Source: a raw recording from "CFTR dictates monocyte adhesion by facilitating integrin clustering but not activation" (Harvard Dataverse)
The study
The authors investigate how the chloride channel CFTR, mutated in cystic fibrosis, affects monocyte adhesion and the integrins involved. This collection holds flow-chamber recordings from three experiment days, with or without the chemokine CCL2 and with 0, 10 or 50 µM CFTR inhibitor.

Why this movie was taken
It is one field of the CCL2, no-inhibitor condition, to be compared with the others. "Adherence" names the assay, not what each cell does. The monocytes' source is not recorded (human blood monocytes are used elsewhere in the study). The paper describes a chamber coated with P-selectin and ICAM-1. Greyscale is transmitted light with DIC-like relief; there is no fluorescence, and integrins are not labelled. Dark bands at top or bottom appear to be channel walls. Flow runs right to left (inferred). One panel, 512 x 512 px, about 0.97 µm per pixel (inferred); 30 raw frames, 0.1 s apart, 0 to 2.9 s (rate inferred, no timestamps). Contrast is fixed, without registration or shading correction. Shear stress and time since perfusion began are unknown; no addition during the movie is recorded. Cell density differs between fields, and the clip is very short.

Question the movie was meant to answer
Under flow with CCL2 and no inhibitor, which monocytes stay in place and which move, and how, over about 3 s?

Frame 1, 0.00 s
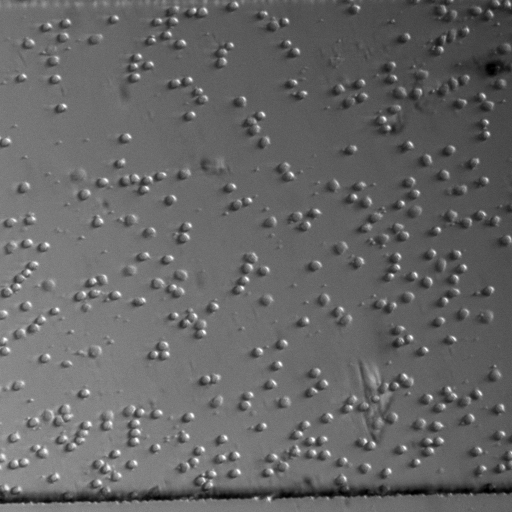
Monocytes patrol the blood and leave it by gripping the vessel wall, and this chamber reduces that wall to a few molecules. P-selectin binds PSGL-1 on the cell through bonds that form and break quickly, so a cell pushed by flow can tether and roll. ICAM-1 is the ligand for β2 integrins such as LFA-1 and Mac-1, which grip weakly until activated. In other work, CCL2 acting through CCR2 triggers that activation within seconds or less, turning rolling into arrest. The study asks whether CFTR contributes to this step; here CFTR is uninhibited, so this field serves as the chemokine-stimulated reference.

Several hundred cells already populate the surface, so accumulation began before the clip. Most are compact, round and roughly 10 µm across, without obvious spreading, which fits rolling or recently arrested cells. Many sit in short rows and small clusters, perhaps because captured cells help catch others, though chance crowding or aggregation could also do this. Some look larger and paler, possibly a different cell type or cells slightly out of focus. One still frame cannot separate arrested cells from rolling ones; displacement over the next 3 s must do that, and integrin state remains an inference.

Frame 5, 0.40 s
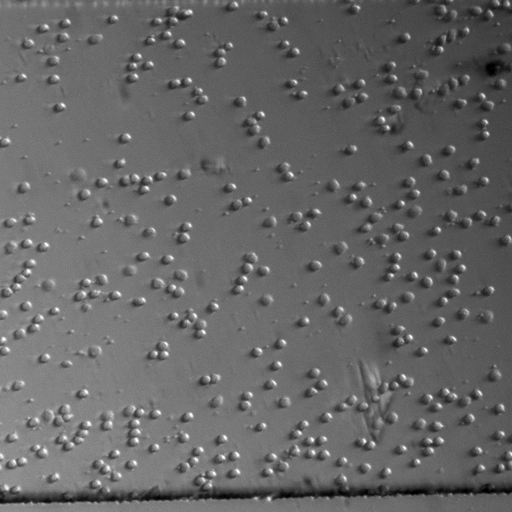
Flow is now sorting the monocytes by grip: most hold position, while a compact, round minority travels downstream. Many of these movers advance about 1 to 3 µm in 0.4 s, only a few µm/s, slow enough to fit rolling on P-selectin rather than free drift. A few go further. One separates from its neighbour, moving about 6 µm, mostly in the first 0.2 s, and another near the upper wall covers roughly 13 µm. Such uneven pace fits selectin bonds that break at the cell's rear as new ones form at its front, though rotation itself is not resolved.

The larger, paler cells scarcely move. That fits flattened, firmly attached cells, making spreading a stronger alternative to the focus or cell-type explanations offered earlier. Their hold, and that of many compact cells, is probably integrin–ICAM-1 adhesion, but 0.4 s cannot distinguish arrest from very slow rolling or a pause. The shared direction of movement supports the inferred flow.

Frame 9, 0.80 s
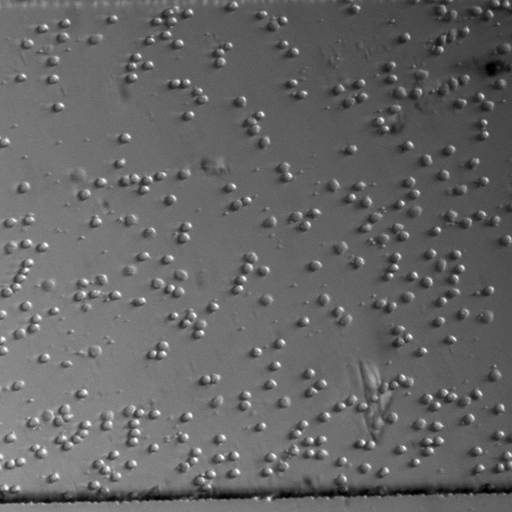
The monocytes keep the same split: most still hold against the flow, while a compact, round minority creeps downstream at the earlier pace, about 1 to 3 µm in this 0.4 s. Unbound cells now show what free drift looks like. Between 0.6 and 0.8 s one crosses near the lower wall as a faint streak, at roughly 1.8 mm/s, and a second passes in the upper part of the chamber. The creepers are hundreds of times slower, so bonds must be holding them back, and rolling on short-lived P-selectin–PSGL-1 links fits best. Neither passing cell is caught.

A cell beside two neighbours in the lower half of the chamber shows how changeable the grip is. It advances about 5 µm, mostly in the first 0.2 s, then nearly stalls while its neighbours stay put. Probably a few bonds gave way and fresh ones caught it; CCL2-triggered integrin engagement could also brake it, but this slowing is too brief to call arrest. Near the upper wall, another fast cell leaves its neighbour and closes on cells downstream, so small groups can form or break up simply because members move at different speeds. The larger, paler cells remain in place, consistent with firm attachment.

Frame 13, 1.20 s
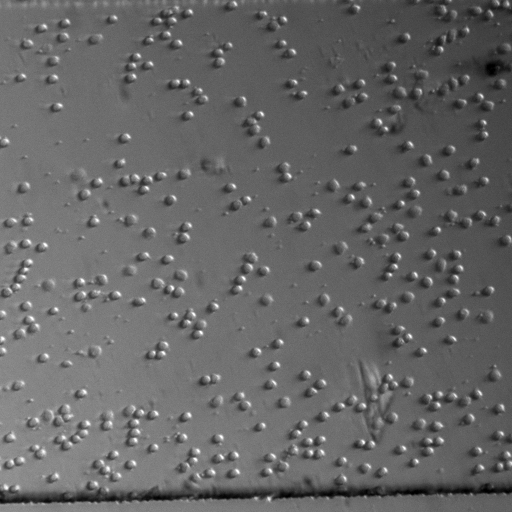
Holding still for a moment does not mean a monocyte has arrested. Beside the scratched patch in the lower half of the chamber, a compact cell moves less than 1 µm up to 1.0 s. At 1.1 s its image is paler, with a faint ghost ahead of it, and at 1.2 s it sits about 11 µm downstream. It therefore let go during the 1.1 s exposure and probably covered the gap within a few tens of milliseconds. It leaves a paler, stationary neighbour and ends beside cells further along. That abrupt release is best explained by a few load-bearing bonds failing together, since firmly activated integrins should not let go so easily. The cell is already sharp at 1.2 s, so it has been stopped again; whether by new bonds or by contact with those cells is not clear.

The cell nearer the chamber's midline, in a vertical pair, shows a milder version: it slips about 5 µm by 1.0 s and then stalls, while its partner stays. Near the lower wall, a small cluster loosens and one member is smeared, probably by fast motion. Most other cells hold or creep only 1 to 4 µm, so adhesion still dominates.

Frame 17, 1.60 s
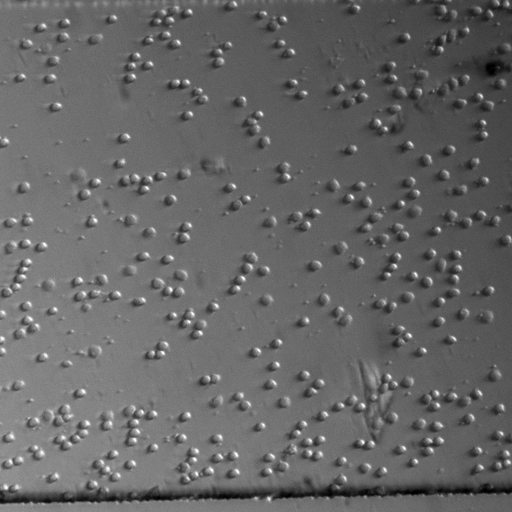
The monocyte that broke loose beside the scratched patch has been caught again. After its 11 µm jump it advances only about 1 µm in 0.4 s and sits against the downstream cells, so its release was a slip between holds, not detachment into the stream. New P-selectin bonds probably braked it, perhaps helped by contact with those cells or by their shelter from the flow. Fast integrin activation by CCL2 could add to the grip, but its remaining creep leaves arrest unproven.

Near the lower wall, the place where a cell was smeared at 1.2 s holds distinct round cells beside the loosened cluster from 1.3 s on, which suggests that the fast mover slowed there too, although the blur prevents a certain match.

Elsewhere, compact movers advance about 1 to 3 µm, including one that draws away from a paler neighbour toward the downstream side. Most monocytes, and nearly all the larger, paler ones, stay put, so recapture helps keep the population on the surface.

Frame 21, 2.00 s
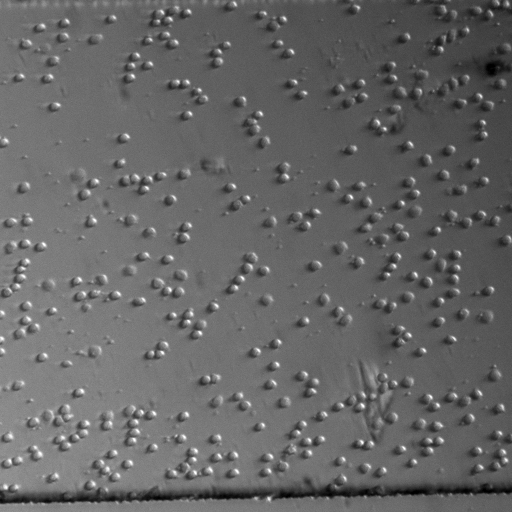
Some monocytes now lose their grip altogether, and what follows differs. Upstream of the scratched patch, a compact cell still in its cluster at 1.7 s is a pale ghost at 1.8 s, with a faint streak running downstream from it; by 1.9 s a round cell sits among holders just past the patch, about 70 µm away. The streak joins the two places, so this is very probably one cell, moving at roughly 700 µm/s or more. That is far too fast for the slow rolling seen elsewhere, so its bonds had probably all failed before it was caught again. The upstream member of a pair nearer the lower wall is instead lost. It is gone by 1.7 s, when a streak runs downstream from its place; the streak advances at about 1.5 mm/s and leaves the field by about 1.9 s.

The cell that jumped at 1.2 s slips again, by 3 to 4 µm, mostly before 1.8 s, while its new neighbour stays put. Its catch was therefore a pause and not arrest, as expected of selectin bonds or of integrin contacts that do not last. Most monocytes stay put or creep 1 to 3 µm, so these releases are exceptions.

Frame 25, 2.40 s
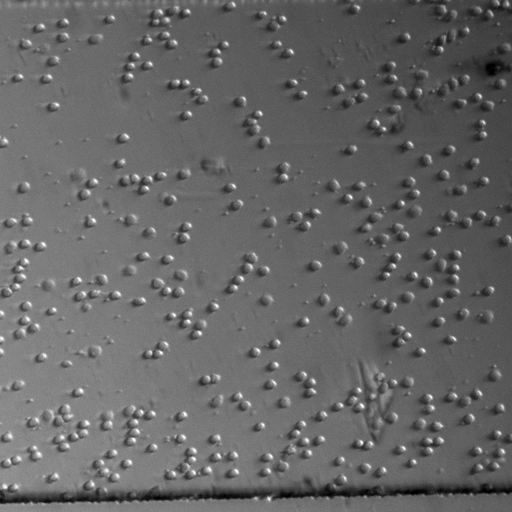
Another monocyte breaks free. Near the middle of the chamber, the compact upstream member of a slanted pair fades at 2.3 s and is gone by 2.4 s, while its neighbour holds. A streak begins beside the pair at 2.3 s and continues at 2.4 s along almost the same line, ending in a blurred cell body at another holder about 80 µm downstream. The continuous path makes this very probably the released cell, travelling at about 500 µm/s or more once its bonds had failed. A longer streak in the upper half advances at about 1.9 mm/s and marks a truly free cell, so the released one probably stays close to the surface, where flow is slower. Near the lower wall, a cluster member also lets go at 2.4 s: it appears faintly both in its old place and about 17 µm downstream, between two neighbours.

Slower movers are shaped by their neighbours. The cell just caught at the scratched patch advances about 5 µm and is deflected by nearly as much across the flow, probably rolling around a cell in its way. Upstream of the patch, another slips about 5 µm, mostly after 2.2 s, and tucks beside a stationary partner. Most others still hold, so loss remains rare.

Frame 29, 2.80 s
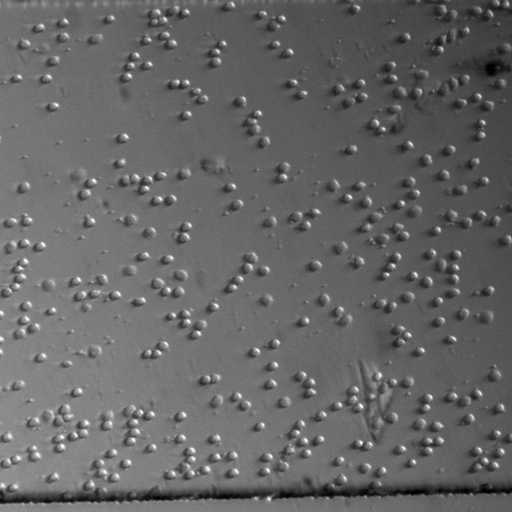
The fast cell of 2.40 s has been caught. By 2.5 s a bright, compact cell sits against the downstream side of the holder where the streak ended, advances about 3 µm by 2.6 s, then only about 1 µm more by 2.8 s. Since its path leads back to the broken pair, this is very probably recapture of a monocyte that had just let go, not capture of a newcomer. The holder barely moves, so its own bonds withstand the encounter.

Braking from hundreds of µm/s to near rest beside an attached cell supports neighbour-assisted capture. In other work, moving tumour cells tend to be caught on the downstream side of an adherent neutrophil, and contact lowers the drag on them (PMC3281875); here, surface P-selectin in the sheltered wake could do the holding. L-selectin–PSGL-1 contacts between the cells are an alternative. CCL2-triggered integrin activation may then stabilise the hold, but 0.2 s is too short to call arrest.

Near the lower wall, the cell that let go at 2.4 s is held between two cluster mates by 2.5 s, so the cluster rearranges without gaining a member. The free cell in the upper half sweeps on and is not caught. Elsewhere, movers creep 1 to 4 µm and most monocytes hold.

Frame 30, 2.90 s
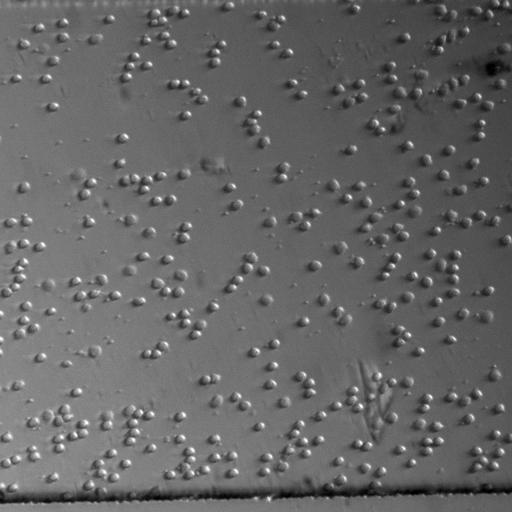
The monocytes essentially hold still through this last 0.1 s, with no clear new release or capture; only a faint streak near the lower wall shows a free cell passing. This is no proof of arrest: a cell rolling at a few µm/s would advance less than 1 µm, near the limit of what the frames resolve. The newly caught cell still sits against its upstream neighbour without a visible slip, which extends its hold but does not tell selectin bonds from activated integrins.

Over the whole clip, about 60% of some 300 monocytes stay within 1 µm, including nearly all the larger, paler ones, probably through integrin–ICAM-1 adhesion. A compact minority, about 40%, creeps or slips between holds, typically 5 µm in all, as expected of P-selectin–PSGL-1 rolling. Movers are commonest near the side walls and rare in mid-chamber, so grip also varies with place, perhaps through uneven coating or flow. One released cell was swept away and two were recaptured beside attached cells; whether capture balances loss is unmeasured. This field alone cannot show what CCL2 or CFTR contributes; that needs the matched conditions.

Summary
The monocytes are held against flow by bonds of different strength: brief P-selectin–PSGL-1 bonds that allow rolling, and β2 integrin–ICAM-1 bonds that, once activated, can arrest a cell. In other work CCL2 triggers that activation, and β2 integrins also slow P-selectin rolling before arrest (PMC10164934, in neutrophils and HL60 cells); neither integrins nor CFTR are visible here. From 0 to 2.9 s about 60% of some 300 cells stayed within 1 µm, including nearly all the larger, paler ones. About 40%, compact and round, crept downstream, typically 5 µm (just under 2 µm/s), the fastest 8–11 µm or more. Grip also changed abruptly. One cell let go at 1.1 s, lay about 11 µm downstream at 1.2 s, and slipped again after 1.6 s. Another left a cluster at 1.8 s and was held past the scratched patch by 1.9 s, about 70 µm on. A third left a pair at 2.3 s, reached a holder about 80 µm away and was still there at 2.9 s. A fourth, gone by 1.7 s, was swept out at about 1.5 mm/s.

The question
This movie answers the question largely. Most monocytes stay in place, while a compact minority travels downstream by slow creep consistent with rolling, short slips between holds (0.80, 1.20, 1.60 and 2.00 s), and release followed by recapture or loss (2.00 to 2.80 s). The two groups separate well: few cells fall between 0.5 and 2 µm of travel. "Staying" still means no resolvable movement for about 3 s, so a pause cannot be told from arrest. Movers make up about 60–70% of cells next to the side walls but only 10–25% in mid-chamber, so position matters. Two same-day fields without CCL2 held fewer cells, and most crept (about 65–85% of tracked objects, typically 8 µm). That fits CCL2 strengthening the grip, but other CCL2 fields ranged from almost none to about 60% moving, and density and perfusion time may differ. Integrin use and any role of CFTR cannot be judged here.

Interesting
First, attached monocytes may help recapture cells that let go. The cells stopped at 1.9 and 2.5 s came from about 70–80 µm upstream, along streaks, while cells crossing freely at about 1.8 mm/s were not caught. Released cells probably stay near the surface; whether cell–cell bonds or sheltered flow stops them is not known. Blocking L-selectin or PSGL-1, and comparing sparse with dense fields using faster imaging, could separate these.

Second, a cell can creep only about 2 µm in 1 s, release suddenly, be held, and slip again, as beside the scratched patch. This could reflect a few long-lived selectin bonds, or integrins engaged only transiently. The slips are clear, their cause is not. Pause-time distributions with β2-blocking antibody, and without CCL2, would test it.

Third, nearly all the larger, paler cells resist flow. Such cells are almost absent from the two fields without CCL2, which favours spreading through integrin adhesion over another cell type, though those fields are sparser. Longer recordings could show compact cells becoming paler, while CD14 labelling and interference reflection imaging would test identity and contact area.

